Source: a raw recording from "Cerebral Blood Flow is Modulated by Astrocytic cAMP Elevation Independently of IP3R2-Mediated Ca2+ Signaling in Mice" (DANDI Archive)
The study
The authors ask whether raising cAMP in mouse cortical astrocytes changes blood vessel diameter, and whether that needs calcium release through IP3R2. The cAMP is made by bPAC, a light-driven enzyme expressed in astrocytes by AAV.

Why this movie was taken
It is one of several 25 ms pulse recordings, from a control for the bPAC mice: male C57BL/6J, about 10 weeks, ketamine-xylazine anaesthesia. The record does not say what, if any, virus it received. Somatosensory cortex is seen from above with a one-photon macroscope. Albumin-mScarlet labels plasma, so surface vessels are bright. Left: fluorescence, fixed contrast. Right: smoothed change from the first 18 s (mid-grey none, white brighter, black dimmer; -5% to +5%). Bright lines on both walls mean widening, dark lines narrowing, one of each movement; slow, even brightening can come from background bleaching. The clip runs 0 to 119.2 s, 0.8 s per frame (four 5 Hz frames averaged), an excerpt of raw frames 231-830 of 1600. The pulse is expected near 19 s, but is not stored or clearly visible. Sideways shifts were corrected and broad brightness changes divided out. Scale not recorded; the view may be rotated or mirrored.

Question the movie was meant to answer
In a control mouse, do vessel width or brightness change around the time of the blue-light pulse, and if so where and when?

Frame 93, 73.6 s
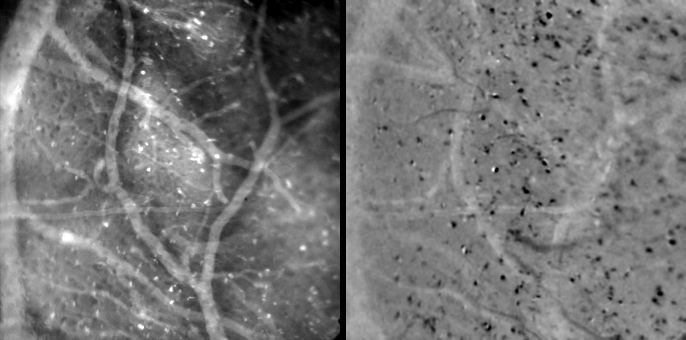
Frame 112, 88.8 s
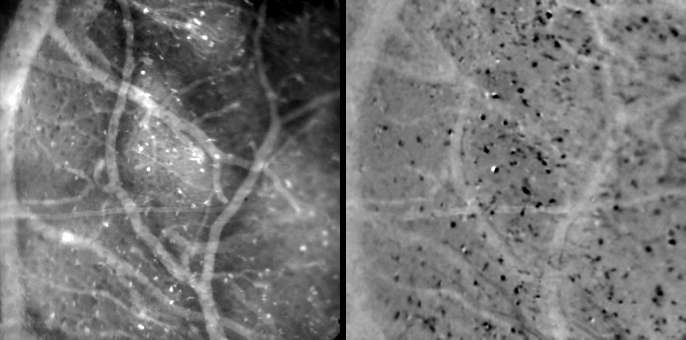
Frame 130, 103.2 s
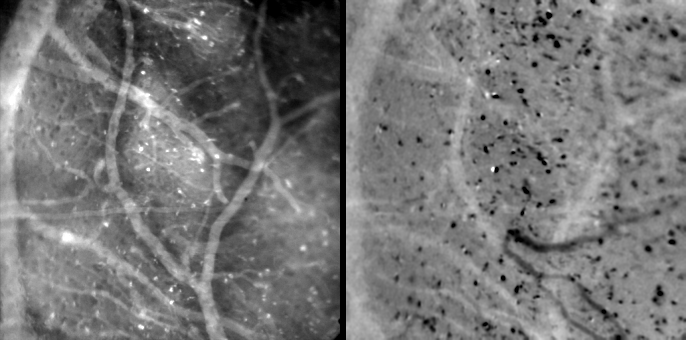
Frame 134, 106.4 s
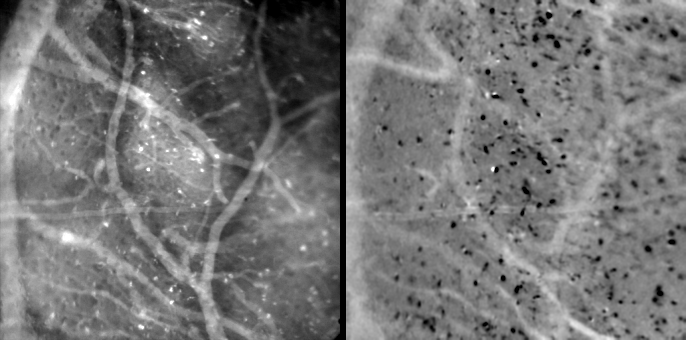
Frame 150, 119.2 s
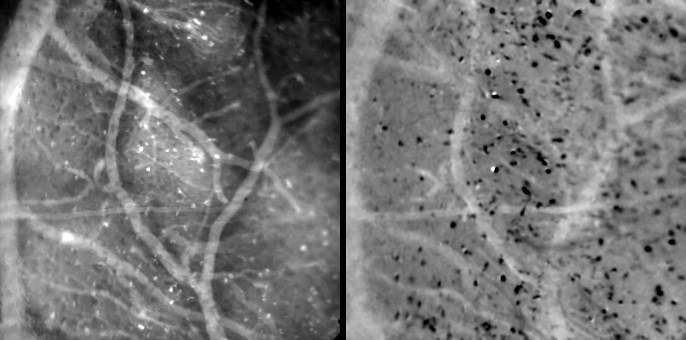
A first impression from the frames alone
Discrete cell-rich and plasma-rich stretches repeatedly travel one way through a probable venule. Seen: branches, bend and hook are dark at 84.8 s, while by 88.0 s the dimming is in the outer hook and far-edge vessel. At 103.2 s the branches and bend are darkest, and by 104.8 s the branches have cleared while the outer hook and far-edge vessel are dark. At 106.4 s bright signal fills the branches. Bright stretches follow the same route at 68.0-71.2 s. Established knowledge: red cells displace labelled plasma, so local hematocrit can change brightness without a width change. Inference: blood composition is being carried from branches to hook, which would allow flow direction and transit time to be read from a wide-field plasma label. The intervals are irregular, so the stretches may arise from uneven red-cell sharing or intermittent flow upstream. A travelling wall change is less likely but not excluded.

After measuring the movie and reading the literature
Brain-surface vessels carry travelling patches of uneven blood
In anaesthetised mice with fluorescent plasma, some small winding vessels at the brain surface show irregular bright and dark stretches that move one way along them, probably because the share of red cells in the blood is uneven.

First, the limits. There is no red-cell label, second wavelength, depth measure, scale or raw 5 Hz frame. The travel is therefore seen; the red-cell cause, the vessel layer and the vessel type are inferred.

Blood is a suspension, and in small vessels the share of cells varies. With fluorescent plasma, cell-rich blood should look dark and plasma-rich blood bright (established knowledge). The first reader saw such stretches moving from two fine branches through a hook to a far-edge vessel. The pixels confirm it. Delay rises smoothly along the path. The hook end follows the branches by 1.3-1.6 s with correlation 0.84-0.87, while without delay correlation nearly vanishes; 6 of 6 time blocks agree. Speed is about 203 pixels per second. Single events are less tidy: 16 of 18 run forward from one branch and 17 of 18 from the other.

Could processing produce this? Frames average four raw ones, so short delays are interpolated, but the full path takes two to three frames. A synthetic simultaneous signal gave no delay, and removing the filter changed nothing.

Is the wall moving? At three of four places a change of content explains the profile far better than a change of width. At the far edge width fits better, on an uneven background, so that stretch is undecided.

Under one fixed rule, 23 of 37 segments show repeatable travel: 5 of 7 here, and 3 of 6, 8 of 10 and 7 of 9 in three other movies. Two mice gave 0 of 5. That is three of five mice, including one bPAC mouse, so it is common but not universal here. Activity precedes the expected light pulse. In this movie it grows later, which one trial cannot explain.

Two readings change. The branches seem to be arms of one loop, so merging does not prove a venule. The network also crosses a bright trunk without being hidden, and the laboratory's related protocol exposes dural vessels through thinned skull. Dural or meningeal vessels are therefore likely but unproven. If so, brightness in such recordings can come from vessels that are not cortical.

Travelling oxygenation or cell clumping would look the same. Uneven sharing of cells at branches is a known mechanism, but was not tested.

The nearest paper opened, PMC9606131, reads capillary flow from red-cell gaps in the same kind of label. What remains is the seconds-long stretches in a slow wide-field recording. I found no report, but the source paper could not be opened. I call it a new case of a known kind. Two-photon imaging of labelled red cells with depth would settle layer and cause.

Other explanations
1. Travelling wall change as main cause, about 4%: content-only fits beat width-only at 3 of 4 places, but not at the far edge. Wall movement below resolution, in addition, is not excluded.
2. Travelling oxygenation change at constant haematocrit, about 9%: would travel identically; one wavelength cannot separate it. Needed test: two-wavelength imaging; cannot be run here.
3. Carried red-cell clumping or other scattering, about 5%: not separable here.
4. Stop-start flow changing the whole path at once: rejected as direct cause by the zero-lag correlations; possible upstream source of the stretches.
5. Flicker, bleaching, movement, focus, background division, high-pass: a simultaneous synthetic signal gives no lag gradient and removing the high-pass changes nothing. Background division may explain weak opposite-sign flanks. About 1% together.
6. Heartbeat or breathing aliased at 5 Hz, about 2%: power is broadband, largest bin 12-14% at 0.117 Hz. Raw frames would test it further.
7. Blue-light effect: not evident but not tested properly. One trial; the hook-pixel SD is 0.96 before, 0.93 after, 1.29 late; the hook-average SD rises 0.55, 0.65, 0.91. This late rise is unexplained.

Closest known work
Nearest, PMC9606131 (opened in passages): same liver-made albumin plasma label; two-photon capillary speed at 116-220 Hz from cross-correlating intensity at two points, citing Chaigneau 2003. Same: delay of red-cell gaps in labelled plasma gives flow. Left as new: seconds-long stretches followed across a wide-field 5 Hz recording, in larger surface vessels.
PMC10487464 (opened in passages): macroscope, Alb-mScarlet, thinned skull with dural vessels observable; reads arteriole diameter.
PMC6750893 (opened in passages): unequal red-cell sharing gives haematocrit heterogeneity in cortical capillaries; a candidate cause. Differs: capillaries, mainly time-averaged.
PMC8823698 (opened in passages): full-field absorption-fluctuation angiography in chick embryo; red-cell/gap contrast, no plasma label or transit along venules.
PMC13249855 (opened in passages): wide-field flow direction from labelled red cells, separating calvarial from cerebral vessels; needs labelled cells.
PMC3074458 (opened in passages): pial red-cell velocity by cross-correlation.
PMC7658245 (not opened, search abstract): red-cell passage as OCT intensity fluctuation.

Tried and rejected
Simultaneous flicker or flow stop: rejected. High-pass filter as source: rejected. Width change: rejected at 3 of 4 places, not at far edge. Single-event centroids: too coarse. Network invisible in the mean image: no, 76% of its ridge pixels have bright-ridge curvature against 43% overall. Claim that neighbouring trees are independent: narrowed; tested in one movie only, most peak r at or below 0.25 but diag to branch A is 0.49. Claim that large vessels are steady: probes in one movie only, sd 0.08-0.22% in 7 trunk and left-vessel probes away from the branches, 0.28 on the artery. A trunk probe with r 0.82 lies on a crossing branch. No raw 5 Hz frames, depth, scale or red-cell label.

